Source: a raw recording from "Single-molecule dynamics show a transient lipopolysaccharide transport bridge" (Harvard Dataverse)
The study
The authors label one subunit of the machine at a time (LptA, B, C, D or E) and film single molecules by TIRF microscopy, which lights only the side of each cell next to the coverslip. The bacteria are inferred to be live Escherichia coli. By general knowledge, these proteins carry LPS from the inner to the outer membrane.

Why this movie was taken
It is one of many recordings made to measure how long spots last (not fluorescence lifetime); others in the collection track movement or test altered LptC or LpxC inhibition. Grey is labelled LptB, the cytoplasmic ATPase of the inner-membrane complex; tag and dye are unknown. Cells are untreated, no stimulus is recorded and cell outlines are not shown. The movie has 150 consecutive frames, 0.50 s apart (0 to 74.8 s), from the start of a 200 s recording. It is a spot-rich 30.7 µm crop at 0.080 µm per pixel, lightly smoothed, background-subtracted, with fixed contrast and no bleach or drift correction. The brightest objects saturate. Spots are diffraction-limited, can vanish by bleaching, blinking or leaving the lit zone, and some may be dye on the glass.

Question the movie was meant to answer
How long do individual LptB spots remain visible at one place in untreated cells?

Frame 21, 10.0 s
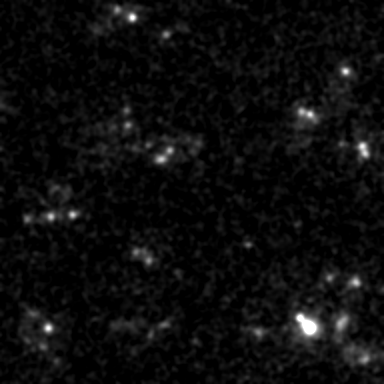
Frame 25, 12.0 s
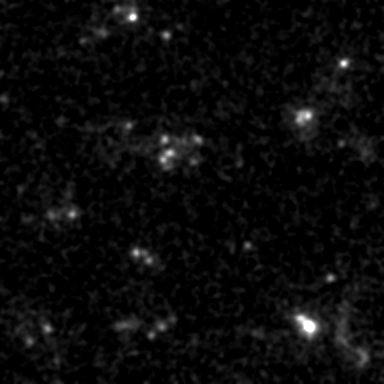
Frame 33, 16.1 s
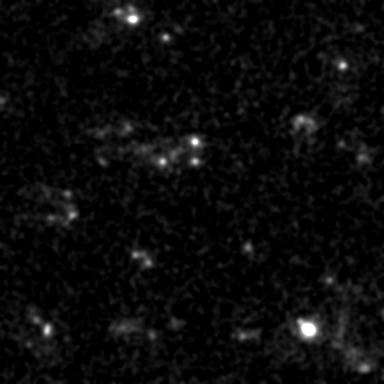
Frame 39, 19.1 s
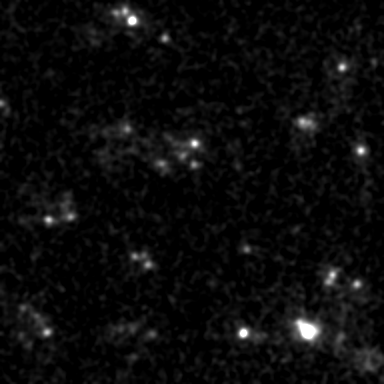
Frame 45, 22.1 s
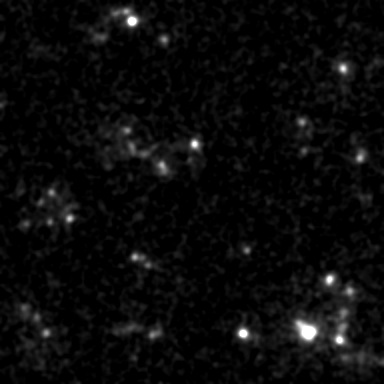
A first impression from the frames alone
One place in a mostly mobile cell captures LptB twice, about 26 s apart. Seen: LptB is compact at one place from about 9.5 to 24.6 s, only haze or nothing is there afterwards, and a compact spot forms again by 51.2 s within roughly 0.3-0.4 µm and lasts to about 60 s. The haze extends several micrometres, so other landing places were available. The notes describe both stays but do not connect them. A second place about 2.5 µm along the haze is also occupied both at 0-2 s and at 51.2 s. Inference: captures may happen at a few long-lived anchors, such as outer-membrane LptD/LptE sites, that outlast any one LptB stay. From other work, outer-membrane proteins in E. coli move very little, so such anchors could stay put for a minute.

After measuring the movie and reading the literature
Stage drift makes two stops look shared
A labelled transport protein stops twice in the same small region about 26 seconds apart, but once the sliding of the microscope field is removed the two stops lie about 0.44 micrometres apart, so this one pair does not show one spot being used twice.

The decisive test of an LptD/LptE anchor, an LptD image of the same cell, cannot be run, and neither can the 200 s map with cell outlines. The tests that could be run went against the claim or found nothing beyond chance.

LptB, the ATPase of the inner-membrane LPS exporter, appears here as moving haze that sometimes halts as a sharp spot. The first reader saw two halts about 26 s apart, apparently at one place, and proposed a long-lived anchor.

Both halts are real (one pair, one region): frames 23-50 and about 102-122, with only haze between. The shared place is not. The raw excerpt was not drift-corrected, and this alone produced the appearance: the field slides by about 6.5 pixels (0.5 µm), mostly during the first halt. Raw, the halts average 0.25 µm apart; corrected, 0.44 µm, each steady to about 0.05 µm. A nearby static spot agrees; aligning on the haze itself gives a smaller 0.3-0.4 µm. A fixed single anchor would not move that far. Smoothing and averaging do not create this offset.

Two supporting details also fail. At 9.5 s the spot halts elsewhere for three frames, then jumps 0.65 µm. The 'second place' is two places about 0.85 µm apart.

Coincidence at 0.44 µm is cheap: 25% within the upper patch, 8% over the whole haze.

Do halts re-use sites in general? In four LptB movies, after dark gaps over 5 s, 14 of 108 halts fell within 0.16 µm of an earlier one, against 10.3 expected; within 0.48 µm, 40 against 37.4. Against my reading, one movie has an excess at long gaps (5 of 14 against 1.2), and a looser test without the dark-gap rule gave 32 against 18.0. Without that movie the count is 8 of 86 against 8.2. The same test detects quick re-appearances, as blinking or brief dropouts would give (15 of 39 against 2.2), so it can see re-use. LptA gave 4 of 28 against 2.6; LptC, 0 of 7, is too few.

The source paper could not be opened. The nearest opened papers report outer-membrane components immobile for minutes and LptD in islands, making stable sites plausible, but LptD all around the cell with docking points apparently not limiting. Nothing positive is left as new.

I conclude (about 87%) that these are two independent halts made to look shared by drift. That they are bridge captures is inference, untested here.

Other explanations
A. One point-like LptD/LptE anchor used twice: about 3%. For: stops near each other. Against: 0.3-0.46 µm apart under every alignment tried, while each stop is steady to about 0.05 µm; outer-membrane proteins and LPS showed no FRAP recovery over 2 minutes, so one anchor should not move that far. Would need an LptD map.
B. A preferred patch about 0.5 µm wide (LptD cluster, growth zone or cell end): about 6%. For: three stops lie in the top of this haze; LptD forms islands. Against: at 6 px (0.48 µm) LptB re-use is 40 of 108 vs 37.4 expected; chance alone gives 8-25% here.
C. Same dye dark for 26 s and returning at one site: about 3%. Against: different position; diffuse signal rises from 7.7k to 22k over frames 99-102 before the spot sharpens.
D. Dye on glass or a camera defect: about 1%. Against: jump of 0.65 µm at frames 22-23, and the spot follows the field drift, which a hot pixel would not.

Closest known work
Nearest opened: PMC11898776 (matched passages; mBio 2025). E. coli LPS transport followed with labelled wheat germ agglutinin; LptD is around the whole periphery, including poles without LPS transport, and the authors say outer-membrane docking points do not appear limited. Same topic; no single-molecule re-use test; argues against few scarce anchors.
PMC11912417 (matched passages; PNAS 2025): LPS and OmpF immobile in FRAP for 2 minutes; LptD and BamA in randomly distributed islands. Same premise of stable sites; no LptB landing data.
PMC5147803 (matched passages; PLoS One 2016): TonB and FepA confined to 0.27 and 0.18 µm radii; another inner/outer-membrane pair, no recurrence test.
PMC10842706 (source): not openable.
Left as new: nothing positive; only a negative re-use count on short excerpts.

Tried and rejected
Raw coordinates rejected because the field drifts. First automated tracking returned no output, replaced by; automatic and manual drift agree to about 0.5 px. The first pair test showed an LptB excess within 2 px at gaps over 10 frames (32 vs 18.0), which goes against my reading; it did not require the site to be dark in between, so flickering static spots counted. With a mostly dark gap it is 14 of 108 vs 10.3, 10 vs 5.9 at gaps over 30 frames, Poisson P about 0.08 by my estimate. Earlier 0.5 µm patch rival lowered after a check. Not testable here: LptD co-image, cell outlines, the full 200 s. A search for repeated binding at one site found nothing closer.

